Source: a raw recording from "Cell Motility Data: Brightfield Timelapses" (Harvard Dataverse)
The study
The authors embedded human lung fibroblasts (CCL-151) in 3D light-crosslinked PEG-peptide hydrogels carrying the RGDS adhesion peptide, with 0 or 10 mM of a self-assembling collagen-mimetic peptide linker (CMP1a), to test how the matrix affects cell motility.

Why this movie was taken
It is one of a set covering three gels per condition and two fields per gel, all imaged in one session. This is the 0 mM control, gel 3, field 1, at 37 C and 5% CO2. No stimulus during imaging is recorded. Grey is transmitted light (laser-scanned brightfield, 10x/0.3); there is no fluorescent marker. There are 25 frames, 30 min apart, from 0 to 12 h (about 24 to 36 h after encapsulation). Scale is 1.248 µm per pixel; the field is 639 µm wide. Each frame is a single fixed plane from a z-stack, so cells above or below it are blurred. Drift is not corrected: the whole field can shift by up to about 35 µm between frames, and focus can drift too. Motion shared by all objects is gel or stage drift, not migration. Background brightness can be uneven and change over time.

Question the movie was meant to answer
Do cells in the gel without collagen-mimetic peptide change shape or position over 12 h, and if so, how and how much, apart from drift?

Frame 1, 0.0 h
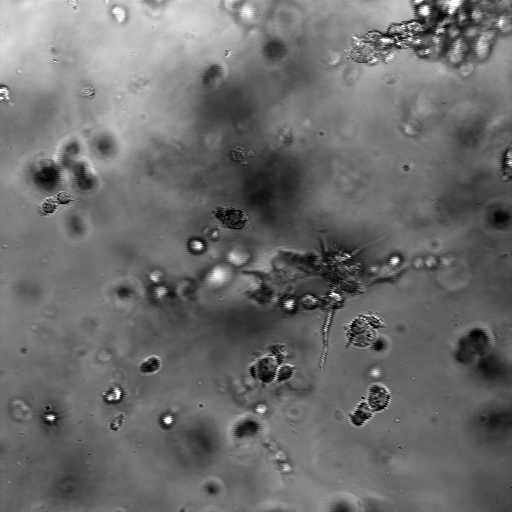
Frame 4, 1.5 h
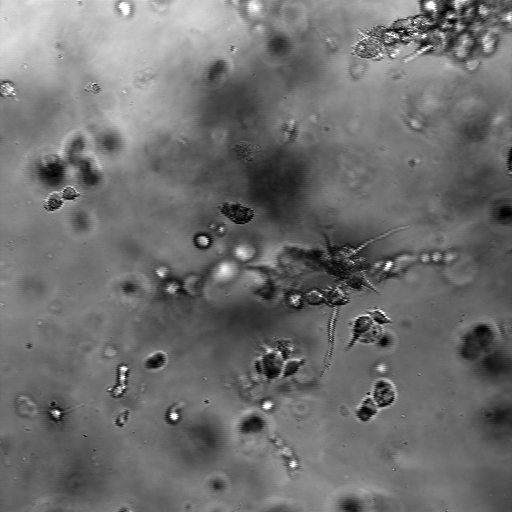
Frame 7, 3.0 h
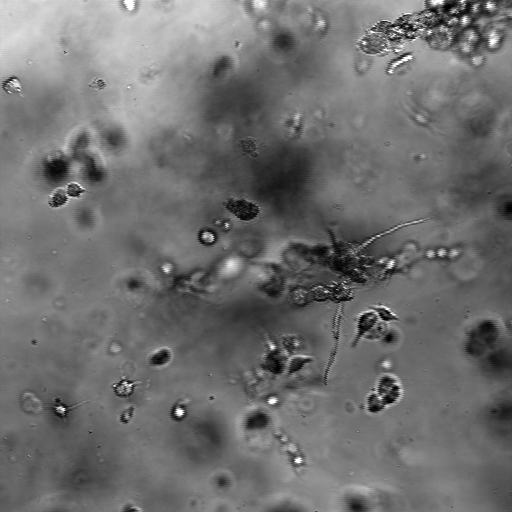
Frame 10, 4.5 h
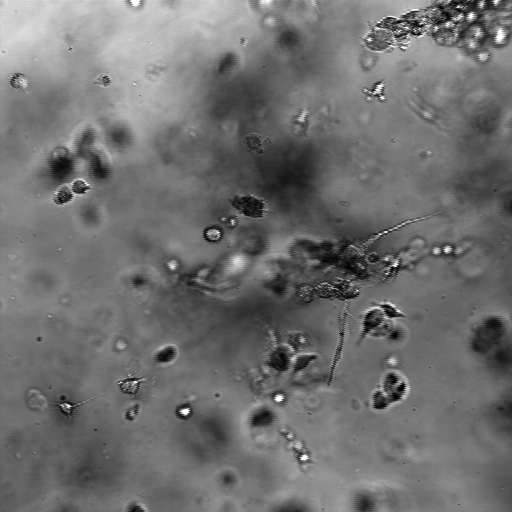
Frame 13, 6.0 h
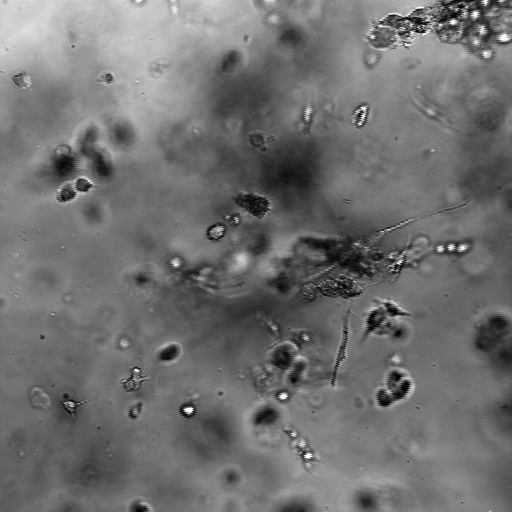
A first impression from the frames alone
One round refractile cell passes through a full late-spreading sequence, and its interior changes before its outline. Seen: the body is a smooth sphere with one lens-like highlight until about 3 h. The highlight breaks into a mottled texture around 3.5 to 5.5 h while the outline is still nearly round. It then becomes oval and ragged (6.5 to 8 h), elongated (8.5 to 9.5 h) and spiky (10 to 11 h), and finally draws in, keeping one long fibre (12 h). The notes describe the early sphere and the later ragged, spiky cell separately. The close-ups show one object. Inference: loss of the lens-like look may be an early optical sign of cortical relaxation or of a volume change before symmetry breaking. Slow focus drift, or a dying cell that blebs and then shrinks, is the alternative.

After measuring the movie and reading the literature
Round cell spreads late; interior-first change fits focus drift
One round lung fibroblast in a gel really does sprout protrusions and crawl after about 6 hours, but the earlier loss of its bright lens-like spot was also seen in six other round bodies that did not visibly spread, so it is not a marker of spreading and slow focus drift is the likely cause.

The test that would decide the cause, refocusing this cell through its z-stack, cannot be run, because the files hold one fixed plane per time. That excerpting could itself have produced the interior change. There is no projection or averaging, saturation is slight and no frames repeat.

The cell left of the central cluster is a single object over all 25 frames, followed against a fixed pair of small spheres. It goes from a smooth bright sphere to a granular sphere, then to a ragged, spiky, displaced cell.

The stated order is seen in this one cell. After correcting a constant scan-row offset, a single dome explains 84-87% of core variance until 1.5 h, 66% at 2.5 h and 50% at 5 h. The aspect ratio stays at 1.04-1.10 until 4.5 h and reaches 1.26 at 6.5 h.

The late phase is real behaviour. Processes grow left and downward from about 7 h, while a refractile tail holds until 9.5 h and then retracts about 17 um by 11.5 h. The body shifts about 19 um. This is protrusion and rear release, not shrinkage to one fibre, and it argues against death. The nearest paper opened, PMC3857815, describes such movement for dermal fibroblasts in PEG gels, so nothing new is left there. Delayed spreading was seen in 1 of 5 other movies.

The proposed meaning does not hold up. Of 8 separate round bright bodies found automatically and sorted by eye in four of the 0 mM movies, 7 lost their dome, and 6 of those 7 put out no protrusions. One isolated sphere fell from 97% to 51% at aspect ratio 1.13-1.22. Losing the lens spot therefore does not mark a cell about to spread. In the main movie, 3 of 3 automatically found dark bodies end blurrier than they began, as does a dark oval. Axial drift would explain both; this is inference.

Several measurements do not help that reading. Edge strength falls in bright bodies as well. A dark compact cell and a debris patch change non-monotonically. One control body dims abruptly and may have died. Texture variance in the target stays flat during the change. In Gel 3 field 2 a cell darkens before spreading while dark references change little, though a non-spreading neighbour also dims, less far. So a true optical precursor is not excluded. Early tension loss is known in MDCK cells on flat substrates over minutes (PMC3728925), but nothing here measures tension.

The record does not mention this cell, and the source paper could not be read. Verdict: ordinary late spreading in one cell, plus an interior change most likely due to focus.

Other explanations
A. Cortical relaxation or volume change before symmetry breaking. About 10%; untested (no tension, volume or actin measure). For: interior precedes outline; in Gel3_Image2, cell A darkens (core minus background +28 to -7 by 2.5 h) hours before spreading while three dark references there change little by then. Against: 6 of 7 dome-losing bodies did not spread; non-spreading C2 in that field also dims (17 to 8 by 1.5 h), though less far; ring radius shows no step. Non-spreaders could simply have been filmed for too short a time.

B. Dying cell that blebs and shrinks. About 3%; no viability dye. For: ragged outline, falling brightness. Against: multi-hour directed extension, anchored tail, rear retraction, net movement.

C. Early outline change hidden by blur, making the order one of visibility only. Compatible with the best explanation; not testable from one plane.

D. Scan-row offset. Real but constant, so it cannot cause a change over time; it exaggerates texture and spikes.

E. Saturation flattening the early highlight. At most 5 px in the target and none in bead363, which shows the same dome loss; unlikely. It does affect the low sphere (about 20 px to 6 h).

F. Two different objects. Excluded by continuous tracking.

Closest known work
Nearest: PMC3857815 (opened, passages). Dermal fibroblasts in MMP-degradable RGD PEG gels migrate by elongation, attachment, cell body translocation and rear release. Same: the late extension, movement and tail retraction here. Differs: dermal cells; no rounded delay or interior optics in the passages read. Left as new: nothing for the late phase; for the interior-first order, only an untested idea.

PMC3728925 (opened, passages): adhesion of suspended MDCK cells relaxes tension within about 10 min, before further spreading. Same idea as the inferred cortical relaxation. Differs: 2D epithelial cells, AFM, minutes not hours, no transmitted-light texture.

PMC6065389 (opened, passages): bright-field intensity through z is a focal signature for cell pixels. Supports focus altering appearance; other cell types, not about spreading.

PMC5943362 (abstract only): focus control in long bright-field imaging of yeast.

PMC13306593 (opened, passages): related collagen-mimetic gels; no matching observation in the passages read.

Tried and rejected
Local-activity segmentation of the early sphere merged background and neighbours, so its early shapes were dropped for a polar dark-ring fit. Contour thresholding failed for the spiky stage and several neighbours; its aspect ratios were not used (they start at 1.28 because the contour took in background). Texture standard deviation did not separate one lens spot from mottle; it stayed flat (about 25) during the change and so did not support it, and dome-fit R2 was used instead. Ring-fit values after about 8 h were ignored. Dome fit for Gel3_Image2 cell A was uninformative (0.2-0.5 throughout), so core brightness was used. C2's ring fit became erratic after 8 h and was ignored. The edge measure on Gel1_Image2 body L was contaminated late by a passing process. Gel3_Image2 bodies B and F, first read as a reverse sequence, also fit bodies approaching from far out of focus.

Census: the finder also picked blurred patches, process tips, bodies overrun by processes, a cell with processes at 0 h (417,51) and an ambiguous body among fibres (261,395); these were left out by eye. Bodies kept: main (304,289), (245,198), (420,168), (372,376); Gel3_Image2 (475,371); Gel1_Image2 (156,344); Gel2_Image1 (252,47), (169,436). Sorting was not blinded. (420,168) became indented and is partly saturated; (252,47) fell to 0.34 but ended at 0.62. The two 10 mM movies were not sorted: one contact sheet did not reach them.

